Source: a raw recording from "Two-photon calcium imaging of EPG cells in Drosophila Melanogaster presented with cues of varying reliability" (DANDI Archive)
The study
Head-fixed fruit flies walk on an air-supported ball while EPG neurons, the head-direction (compass) cells, are imaged by two-photon microscopy. Visual and/or wind cues of varying reliability are presented, to ask how cue reliability shapes the head-direction signal and how cues are combined and learned.

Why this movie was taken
It is one of many recordings, not selected for what it shows. Adult female Drosophila, fly 6, 60D05/GCaMP7f; brighter means more calcium, a proxy for activity. The protocerebral bridge, a row of glomeruli whose two halves each map the full circle of directions, runs across the frame. A stripe moves with the fly's own turns (closed loop): dim until 19.8 s, then bright. Recorded heading was nearly constant at about 6-15, 34.5-40.5 and 49.5-55.5 s, with turns between, including about 330 degrees in one direction at 42-49.5 s. Top: fluorescence, mean of 12 planes. Bottom: rise above each pixel's 20th percentile, more smoothed; leftover brain movement also shows. 183 frames, about 0.33 s apart, 0-59.46 s; three volumes averaged per frame, so fast changes are blurred and depth is lost. Rigid in-plane motion correction; rotated 90 degrees, possibly mirrored; scale not recorded.

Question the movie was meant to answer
How is EPG activity distributed along the bridge over time, and does its position, width or brightness vary with the fly's turning or the stripe's contrast?

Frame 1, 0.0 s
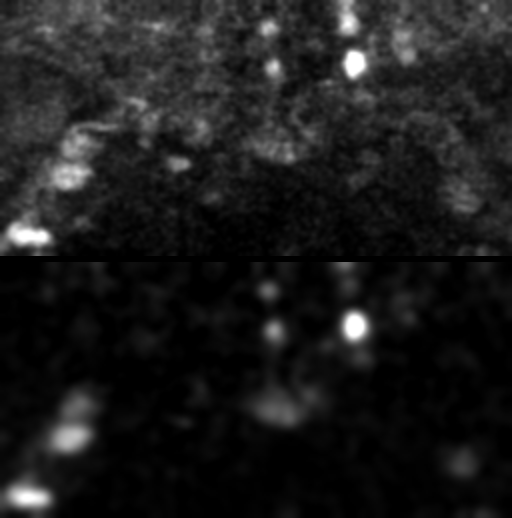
The EPG neurons are the fly's compass. From other work, each has dendrites in one wedge of the ellipsoid body and sends its axon to one glomerulus of the protocerebral bridge, seen here as an arch across the brain. Recurrent excitation and broad inhibition confine activity to one "bump" in the ellipsoid body, and because the two halves of the bridge each map the full circle, the bump appears twice here. PEN neurons shift it when the fly turns, Δ7 neurons shape it within the bridge, and inhibitory ring neurons tie it to visual cues. The experiment asks whether this signal moves, narrows or brightens with turning and with a stripe that goes from dim to bright.

With the dim stripe, the compass is already active in a localized pattern. GCaMP7f is raised in the outer glomeruli of one arm and in a broader patch near the midline, with a weak patch far out on the other arm; most of the bridge between is quiet. That spacing suits two copies of one bump, the weak patch perhaps being its edge wrapping around the map. The compact, round bright spots above the arch are probably EPG cell bodies or neurites outside it. One frame cannot show whether the bump follows heading.

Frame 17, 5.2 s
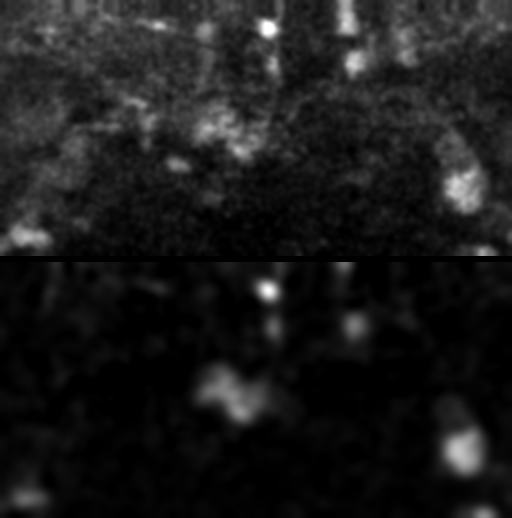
The compass is rotating its bump: both copies move the same way along the bridge, as expected when the heading estimate shifts. After a brief swing toward the far arm by 1.3 s and back past its start by 2.0-2.3 s, EPG activity switches within about a second. The outer glomeruli of the first arm fall quiet, the outer glomeruli of the opposite arm brighten, and the midline patch moves into the first arm's inner glomeruli. The bump then pauses at about 3.6-4.9 s, as recorded heading does, and by 5.2 s the midline patch is farther from the midline, with weak activity extending inward along the opposite arm.

This is what wrapping around a circular map predicts, supporting the earlier reading of the weak patch: as one copy leaves an outer end, it re-enters near the midline. The fly was not yet holding a steady heading, so PEN input during turning probably drives the shift, even with a dim stripe. Of the spots above the arch, one dims while another brightens, consistent with EPG neurites of different tuning.

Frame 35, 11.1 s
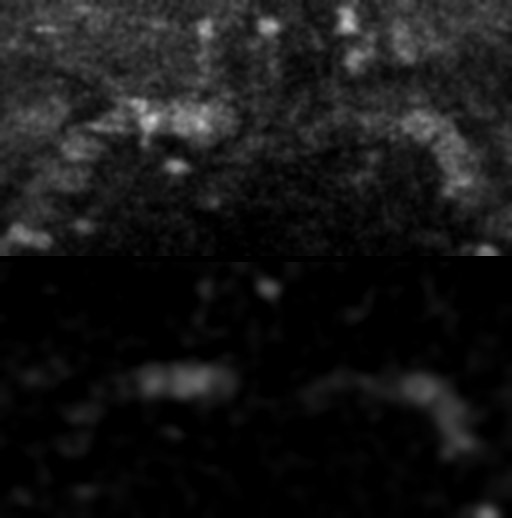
The compass now drifts slowly and then loses strength, although the fly has held a nearly constant heading since about 6 s. Both copies of the EPG bump keep creeping in the same direction: the first arm's copy leaves the glomeruli nearest the midline and spreads outward, while the opposite arm's copy climbs inward from the outermost glomeruli. Between 6 and 10.8 s this adds up to about 40°, nearly one glomerulus of the known map, while recorded heading changes by only a few degrees. The activity stays fairly compact and bright until about 9 s, then dims. From about 10.5 s weak activity also appears in glomeruli that had been silent, in the first arm's outer part and toward the midline on the opposite arm, so the signal is less well confined.

Because recorded turning is minimal, PEN turn input is unlikely to explain this movement. Probably the dim stripe drives the ring neurons too weakly to pin the bump, so it wanders. In other work, EPG bump amplitude is lower when flies turn slowly [PMC5440168], so a fly that has slowed or stopped could explain the fading, but walking speed is not shown. A bright spot above the bridge fades too, consistent with an EPG neurite whose preferred direction the bump is leaving.

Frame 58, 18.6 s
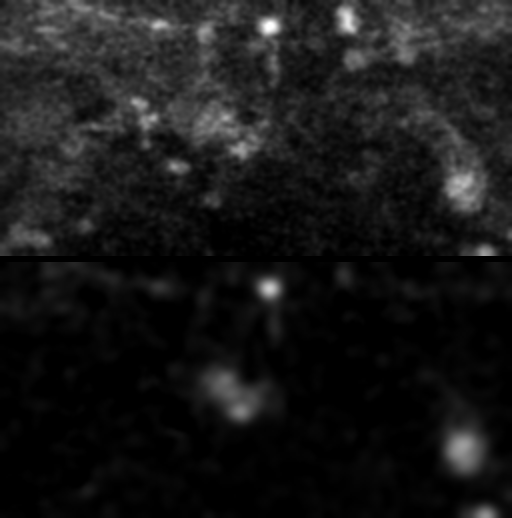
The compass first stays weak and nearly in place, then shifts back as the fly starts turning. From 11.1 to about 14 s, with heading nearly constant, both copies of the EPG bump remain faint, at roughly half their earlier strength, so the drift has largely stopped. Weak activity persists on the far side of the map, in the first arm's outer glomeruli and the opposite arm's inner ones, as if inhibition confined the bump less when its drive was low. Both copies brighten together at 15.0 s, when much of that far-side activity goes, but are dim again by 16.0 s.

By 17.3 s the bump has reversed its earlier direction: the first arm's copy moves toward the midline and the opposite arm's copy slides outward, and by 18.6 s the latter is confined to a compact patch in the outer glomeruli. This shared shift of about 35-40° matches a recorded turn of about 32° between 16.5 and 18 s and fits PEN turn input moving one bump. The stripe is still dim, so contrast cannot explain the sharpening; turning or renewed walking probably strengthens the drive, and inhibition then confines it.

The spot above the bridge that had faded brightens strongly as the bump returns, supporting its reading as a direction-tuned EPG neurite or cell body.

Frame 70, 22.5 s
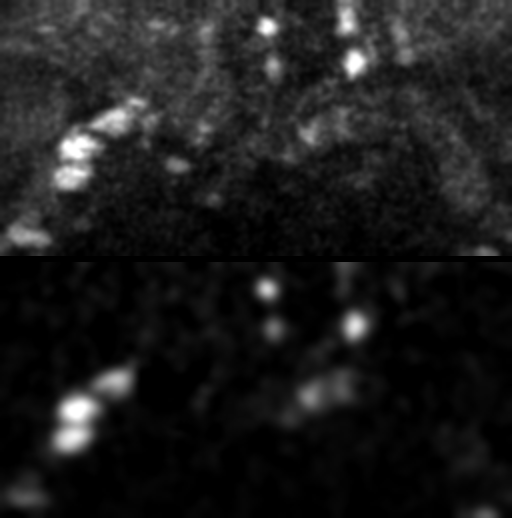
The compass first holds its bump, then rotates it quickly and drives it much harder. Until 20.6 s both EPG copies stay put, flickering in strength, so the stripe's brightening at 19.8 s causes no immediate jump or gain. At 21.2 s the copy near the midline begins crossing toward the opposite arm while the first arm's outer glomeruli start to activate; by 22.5 s the opposite arm's outer glomeruli are nearly silent. This continues the direction seen at 17.3 s and is the earlier wrap-around in reverse. The bump moves by about 100° between 21 and 22.5 s, close to the recorded turn of about 112°, which favours PEN turn input over a jump to the brighter stripe.

The first arm's outer glomeruli now become very bright, well above the opposite copy. Because this follows the contrast change by over 2 s and comes with the shift, turning or faster walking probably contributes. They were also bright at 2 s under the dim stripe, so uneven sampling or expression probably explains much of the asymmetry.

The spots above the bridge and at the field's edges dim together at 21.9 s and return by 22.5 s, when the brain briefly moved, so that dip says nothing about a neurite's tuning.

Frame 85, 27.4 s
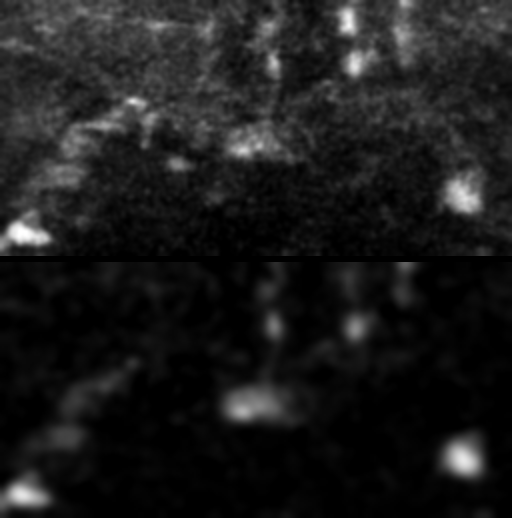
The compass keeps its bump on one part of the map, but swings it to and fro there before rotating it away quickly. From 22.5 to 26.8 s the strong EPG copy stays in the first arm's outer glomeruli, with its weaker partner near the midline on the opposite arm. Within that range the bump drifts outward along the first arm by about 50° by 25.5 s, then jumps back inward by about 60° by 26.5 s, more than one glomerulus each way. Recorded heading turned about 35° in the drift's direction over this time, so the bump is probably following small turns rather than resting under the bright stripe.

By 27.4 s, within about 0.7 s, most of the first arm dims, the midline patch crosses toward that arm, and a compact patch lights up far out on the opposite arm. This reverses the 21-22.5 s rotation, in the direction of the recorded turn, so PEN input is likely. The first arm's outermost patch stays bright as its neighbours dim, perhaps through slower calcium clearance.

The outer copy is now stronger on the opposite arm, so uneven sampling or expression explains the earlier asymmetry better than a turn signal.

The spots nearest the midline, silent until now, return with the midline patch, and a faint process links them, reviving the tuned-neurite reading; the one over the opposite arm's inner glomeruli had stayed active.

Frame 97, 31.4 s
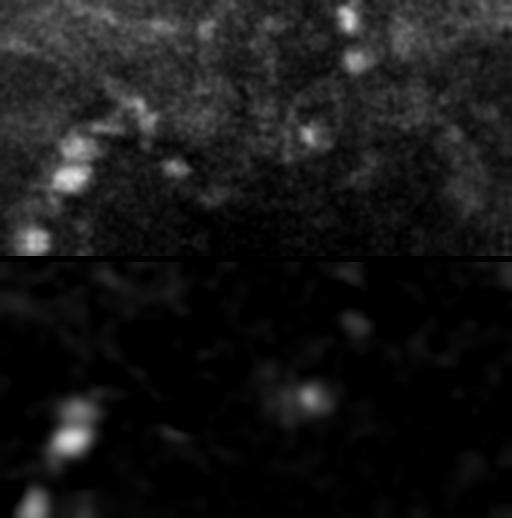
The compass first finishes one rotation, then abruptly turns back. Until 29.4 s the EPG bump creeps on in the direction of the 27.4 s swing: the midline copy moves into the first arm's inner glomeruli, and the opposite arm's outer copy spreads slightly inward. The first arm's outermost patch fades more slowly than the glomeruli beside it, as slowly clearing calcium would.

By 30.1 s, within about 0.7 s, the opposite arm's outer copy collapses, the inner copy retreats to the midline and a compact patch lights up in the first arm's outer glomeruli. By 31.4 s the partner has crossed onto the opposite arm's innermost glomeruli, while the first arm's copy extends inward. This repeats the 21–22.5 s rotation. The bump moves by about 100° in all, matching a recorded turn of about 100° between 28.5 and 31.5 s, so PEN input from a reversed turn is likely. The stripe moves with that turn in closed loop, so visual input could help carry the bump as well.

One spot above the opposite arm's inner glomeruli peaks at 30.7 s as the bump passes. All the spots then dim together as the brain moves briefly from 31.0 s, so their later loss cannot be read as tuning.

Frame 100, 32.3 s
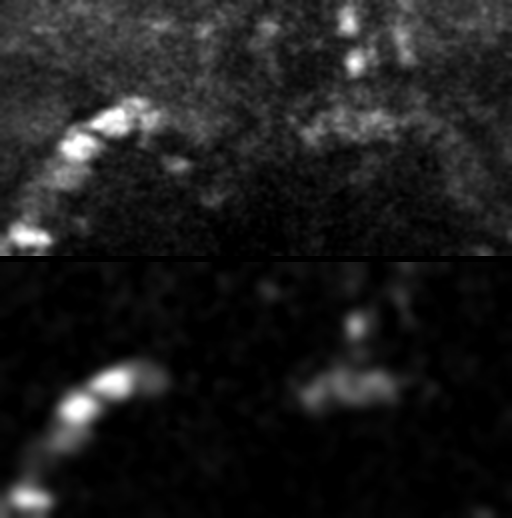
The compass holds its bump briefly, then rotates it further in the direction it took at 30.1 s and activates much more strongly. Until 31.7 s both EPG copies barely move; by 32.0 s activity on the first arm begins shifting from its lower active glomerulus to the next one inward. Within the next 0.3 s that copy advances farther toward the midline and brightens sharply, while its partner spreads outward from the opposite arm's innermost glomeruli. These matched shifts, about 45° in 0.3 s, fit one bump moved by PEN input, probably during a quick turn. Averaging within the frame and slow GCaMP7f decay could widen both copies. Stripe contrast is unchanged, so turning or faster walking is a likelier cause of the gain, although the bump is also entering glomeruli that looked brighter whenever it passed them earlier.

The first arm's outermost patch and the lower spot above the opposite arm also brighten by 32.3 s. Both had dipped while the brain was displaced from 31.0 to 32.0 s, so part of this recovery is movement rather than EPG tuning. The patch probably still carries calcium left from the outer glomeruli that were active until now.

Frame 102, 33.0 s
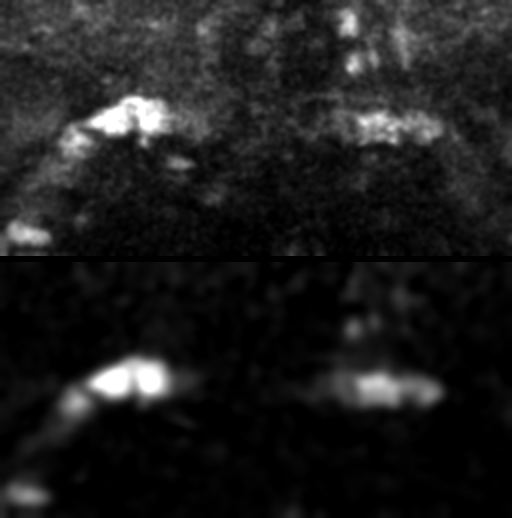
The compass keeps rotating its bump in the direction begun at 30.1 s, with a quick step and then a slower one. By 32.7 s, within one frame, EPG axons in the next inner glomerulus of the first arm switch on strongly while those in the trailing glomerulus start to fade. The opposite copy leaves the innermost glomeruli and brightens farther out. By 33.0 s both leading sides gain more strength and the trailing sides dim further, so the bump is moving rather than just widening. The shift is about one glomerulus, roughly 45° in the known EPG map, and fits PEN input during a turn, with the trailing glomerulus probably lingering partly through slow GCaMP7f decay.

Both copies gain strength at constant contrast, which favours turning or walking drive over the stripe.

The lower midline spot dims as a neighbour appears, as differently tuned neurites would. The first arm's outermost patch fades without moving, so it could still be tuned EPG activity decaying late.

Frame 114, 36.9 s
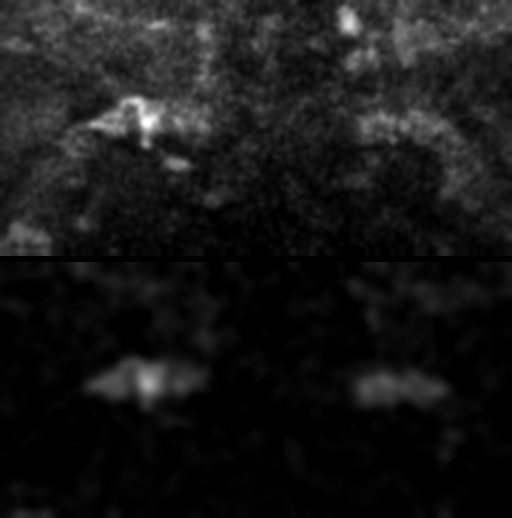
The compass finishes its rotation, then holds the bump in place while its activity runs down. By 34.3 s the EPG axons in the first arm's trailing glomerulus have nearly gone quiet and a glomerulus closer to the midline has come on. The opposite copy's strength shifts outward, so this is a last, slower step of about 25° in the same direction. Recorded heading, after a turn of about 147° in 1.5 s, was by then swinging back about 30°, so a fresh turn does not explain this step; more likely the bump and its slow GCaMP7f signal lagged behind the large turn and were still settling.

From then on, with recorded heading nearly constant from 34.5 s, both copies stay within a few degrees of the same place and fade together to about 40% of their strength by 36.9 s. Under the dim stripe the bump crept about 40° during a comparable hold, so the bright stripe, through ring neurons, may now pin it better, though one comparison cannot prove this. The fading lasts seconds, longer than GCaMP7f decay alone should take, and contrast is constant. Drive to the EPG neurons has therefore probably fallen, perhaps because the fly stopped walking. Bump position is evidently maintained even as its strength falls.

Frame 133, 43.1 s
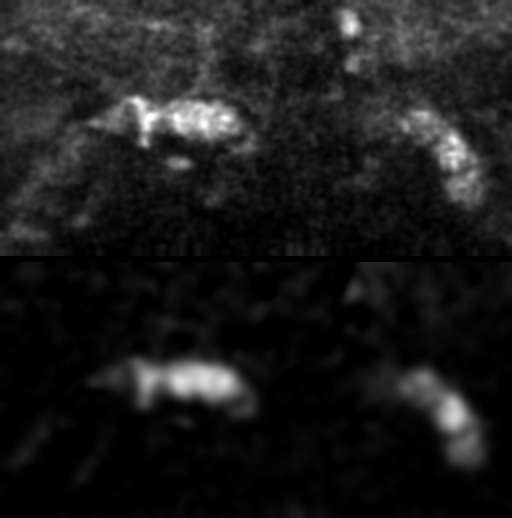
The compass holds its bump through a long pause, revives it in place, then rotates it as the fly begins its large turn. Until 39.9 s, with heading nearly constant, both EPG copies stay in the same glomeruli, within about 10°, recovering slowly from their minimum to about half their earlier strength. This strengthens the case that recurrent excitation, probably helped by ring-neuron input from the bright stripe, can preserve position at reduced activity.

By 41.2 s both copies have brightened strongly without moving, at unchanged contrast. Recorded heading had changed by only about 9° by 42.0 s, so the gain precedes the large turn; the fly probably began to move, raising EPG drive, although walking speed is not shown.

At 42.1 s the first arm's inner edge begins to strengthen. By 43.1 s that copy has moved toward the midline while its partner has moved outward, leaving the trailing glomeruli dimmer. Coinciding with the roughly 330° turn's onset, this matched shift of about 60°, between one and two glomeruli, is good evidence that the bump follows heading, probably through PEN input. The opposite copy gains strength as the first loses some, perhaps through uneven sampling.

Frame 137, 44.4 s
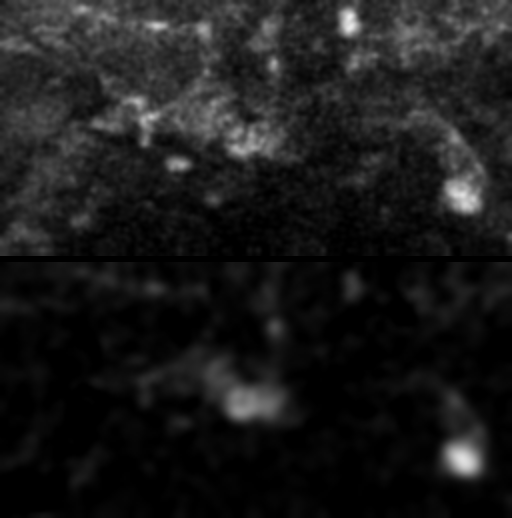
The compass keeps rotating its bump in the same direction through the large turn, slowly at first and then in a quicker step. At 43.5 s EPG activity shifts toward the leading side of both copies, which then barely move until 43.8 s. By 44.1 s the first arm's copy spills into the next glomerulus toward the midline, just as the opposite copy reaches its outermost glomeruli. By 44.4 s the trailing glomeruli are mostly dim, and the opposite copy is a single compact patch.

The matched shift of about one to two glomeruli, roughly 45° each in the known map, fits the turn's average rate of about 44°/s, strengthening the case that PEN input makes the bump track heading. The pause and step may reflect uneven turning.

The first arm's copy dims while the outer patch stays bright at constant contrast, so uneven sampling or expression is likelier than a global loss of drive. A midline spot reappears at 44.4 s as activity nears the midline, as a tuned EPG neurite would. The bump has not yet visibly wrapped to the first arm's outer glomeruli.

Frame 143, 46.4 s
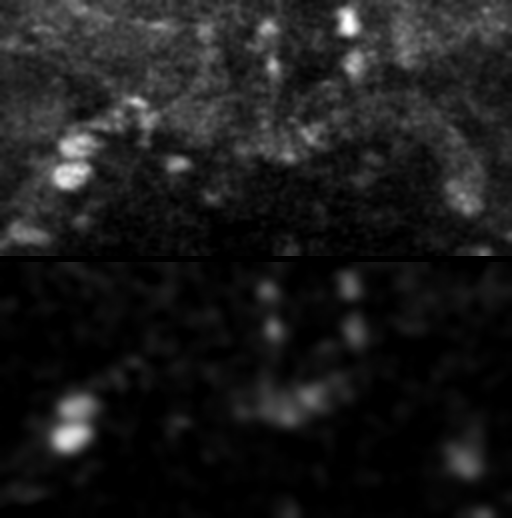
The compass carries its bump around the end of the map, slowly at first and then in one fast step. Until 46.1 s both EPG copies weaken: the outermost patch on the opposite arm stays in place, while the first arm's copy slips onto the midline.

Within the next 0.3 s, two outer glomeruli of the first arm switch on strongly, the midline activity extends into the opposite arm's inner glomeruli and that arm's outer patch fades to a remnant, perhaps partly slow GCaMP7f decay. This supplies the wrap-around missing at 44.4 s and continues the same direction, so one bump is moving around a closed ring.

The step probably spans a glomerulus or more, whereas the turn's average rate predicts only about 15° per frame. The fly probably turned in a burst, driving PEN input, although a jump toward the visually signalled heading is possible.

A spot above the opposite arm's inner glomeruli brightens with the step, as a tuned EPG neurite would.

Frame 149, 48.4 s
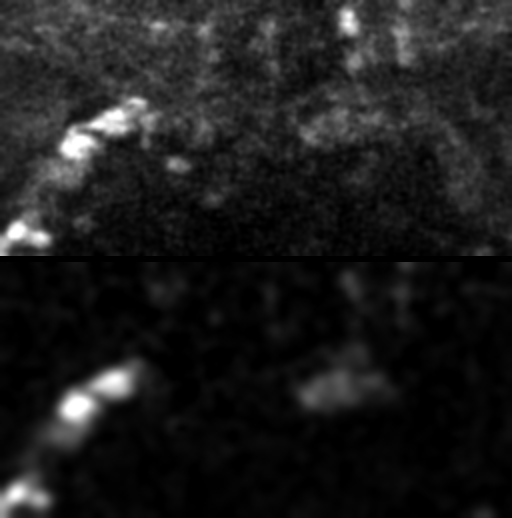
The compass keeps rotating its bump in the same direction after the wrap-around, in two quick steps separated by slower change. By 46.7 s the opposite arm's outer remnant is nearly gone, the partner copy has left the midline for that arm's inner glomeruli, and the first arm's peak has moved one glomerulus inward. For the next 1.3 s the peak holds while EPG axons in the trailing glomerulus fade, probably with slow GCaMP7f decay. By 48.4 s the next inner glomerulus switches on strongly and the partner spreads outward. The bump moves about 55° in 2 s, slower than the turn's average rate, and recorded turning had itself slowed to about 16°/s between 46.5 and 48 s, so PEN input during uneven turning explains this better than a jump driven by the stripe.

The first arm's outermost patch brightens until about 47.4 s, roughly half a second after its neighbouring outer glomeruli, then stays bright as the bump moves on. This slow, late following suggests an EPG cell body or neurite that shares their tuning and clears calcium slowly, rather than a trailing edge. The midline spots fade while one farther out along the opposite arm appears, matching the bump's direction.

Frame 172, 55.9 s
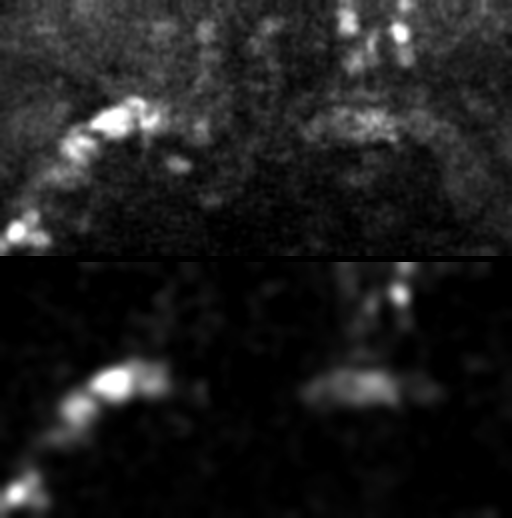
The compass loses drive during the hold after the large turn and slips, then recovers in strength and position. At 49.7 s EPG activity finishes one last shift, peaking one glomerulus closer to the midline on the first arm. By 51.0 s both copies have dimmed sharply and moved back, the first arm's outward and the opposite arm's toward the midline, and they remain there, mostly weak, to 53.3 s.

Heading was nearly constant, so PEN turn input is unlikely to explain this retreat of about 30°, roughly two-thirds of a glomerulus. The first arm's outermost glomeruli gain activity as the others fade, so it is a real shift rather than uneven decay. The bright stripe therefore does not always pin a weak bump, which tempers the conclusion from the 34.5-40.5 s hold. Ring neurons correcting an overshoot is less likely, because the retreat takes the bump farther from the relation to recorded heading it kept during that earlier hold; it creeps part of the way back by 54.6 s.

By 55.9 s both copies are much stronger and past their 49.7 s positions, just after the hold ended; renewed movement probably contributes. A spot above the opposite arm peaks at 49.0 s and brightens again by 55.9 s, each time with the bump at its farthest, as a tuned EPG neurite would.

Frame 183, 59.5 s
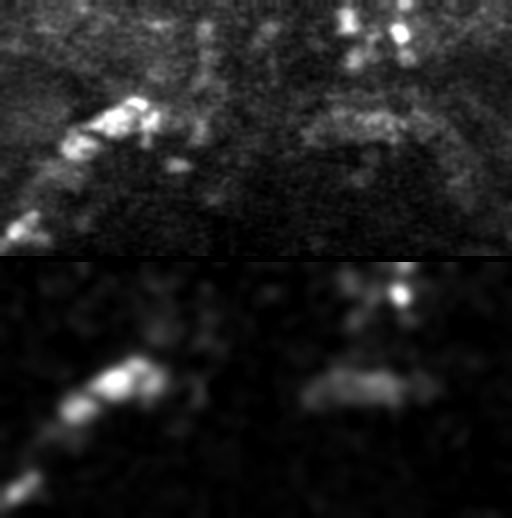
The compass swings its bump back and forth around one angle rather than travelling on around the ring. By 56.5 s EPG activity shifts about one glomerulus toward the midline on the first arm while the opposite copy moves outward and brightens, the direction of the large turn. Between 57.2 and 57.5 s it snaps back: the first arm's outer trailing glomerulus switches on strongly, and the opposite copy dims and spreads toward the midline. A smaller swing forward by 58.5 s and back by 59.5 s leaves the bump close to where it was at 55.9 s, slightly weaker. The swings are about 50° and 35-40°.

Both copies move together, so leftover brain movement is unlikely. The steady heading ended at 55.5 s, and recorded heading had turned about 23° the same way by 57.0 s, so small alternating turns acting through PEN input are the likeliest cause, although heading sampled every 1.5 s is too coarse to show them; ring-neuron correction toward the bright stripe is possible.

Contrast is constant, so the strength changes need another cause. The opposite copy brightens mainly when farther out, which favours uneven sampling. The spot above it stays bright throughout, suggesting broad tuning or slow calcium clearance if it is an EPG neurite or cell body.

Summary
EPG neurons hold the fly's heading as one bump of activity on a ring, shown twice along the bridge. From other work, recurrent excitation and inhibition sustain the bump, PEN neurons shift it during turns, and ring neurons tie it to visual cues. Here both copies moved together in the same direction along the bridge. With the dim stripe, the bump wrapped around the map by 5.2 s, crept about 40° during a steady heading, faded while weak activity appeared in distant glomeruli (10.5-14 s), then reversed at 17.3 s. After the stripe brightened at 19.8 s, nothing changed at once; rotations followed at 21-22.5, 27.4, 30.1 and 32-34.3 s, with swings between. The bump faded in place to about 40% by 36.9 s and revived there by 41.2 s. During the 330° turn it moved nearly a full circuit, about 290°, reaching the end of the map at 44.4 s and wrapping by 46.4 s. It weakened and slipped about 30° at 51-53.3 s, recovered, and swung about one angle until 59.5 s.

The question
Position varies clearly with turning. Compared with recorded heading every 1.5 s, bump movement had a gain near 1, and its changes correlated at about 0.9 with a lag of about 0.25 s, one frame; about 0.2 s is reported elsewhere [PMC12724720]. Width is uncertain: where both copies were well in view it was roughly 80-140°, against about 100° reported in the ellipsoid body [PMC5440168], and glomeruli of unequal brightness, averaging and slow GCaMP7f decay distort it. It did not change as the bump faded at 34.3-36.9 s. Brightness fell during all three steady headings and rose around renewed movement (41.2, 55.9 s), but over the whole movie it correlated only weakly with turning, and walking speed is unknown. It also depends on place: the first arm's outer glomeruli were always brighter. In four other flies, it followed turning strongly in two and not in two. Contrast had no immediate effect at 19.8 s, and two other flies given the same change showed no rise either. Position crept under the dim stripe, held at 34.5-40.5 s under the bright one, yet slipped at 51 s, and the bump matched heading no more tightly after the switch, so a contrast effect remains undecided.

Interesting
1. The bump partly comes loose from heading when it is weak or the fly is still: it crept about 40° at 6-10.8 s and slipped about 30° at 51-53.3 s, but at 34.5-40.5 s stayed in place at about half strength. Position may be stored in reduced activity, or restored by the stripe through ring neurons. The events are clear, the cause uncertain; repeating the holds in darkness, with walking recorded, would separate these.

2. The first arm's outermost patch rises and falls with that arm's outer glomeruli, about 0.6 s late, and stays bright after the bump leaves (27.4, 47.4 s). Its dip and recovery at 31-32.3 s were brain movement. It is probably an EPG cell body or neurite with slow calcium clearance, or another cell labelled by 60D05. Confidence is moderate; unaveraged planes and single-cell labelling would test this.

3. Different spots above the bridge light up with different bump positions: midline ones when activity is near the midline, one above the opposite arm at 49 and 55.9-59.5 s. Each correlates best with particular glomeruli, and their order along the bridge broadly follows the bump's, so tuned EPG neurites or cell bodies are likely. Sudden shared dips (21.9, 31.4 s) were movement. Tracing each in a volume stack would test this.

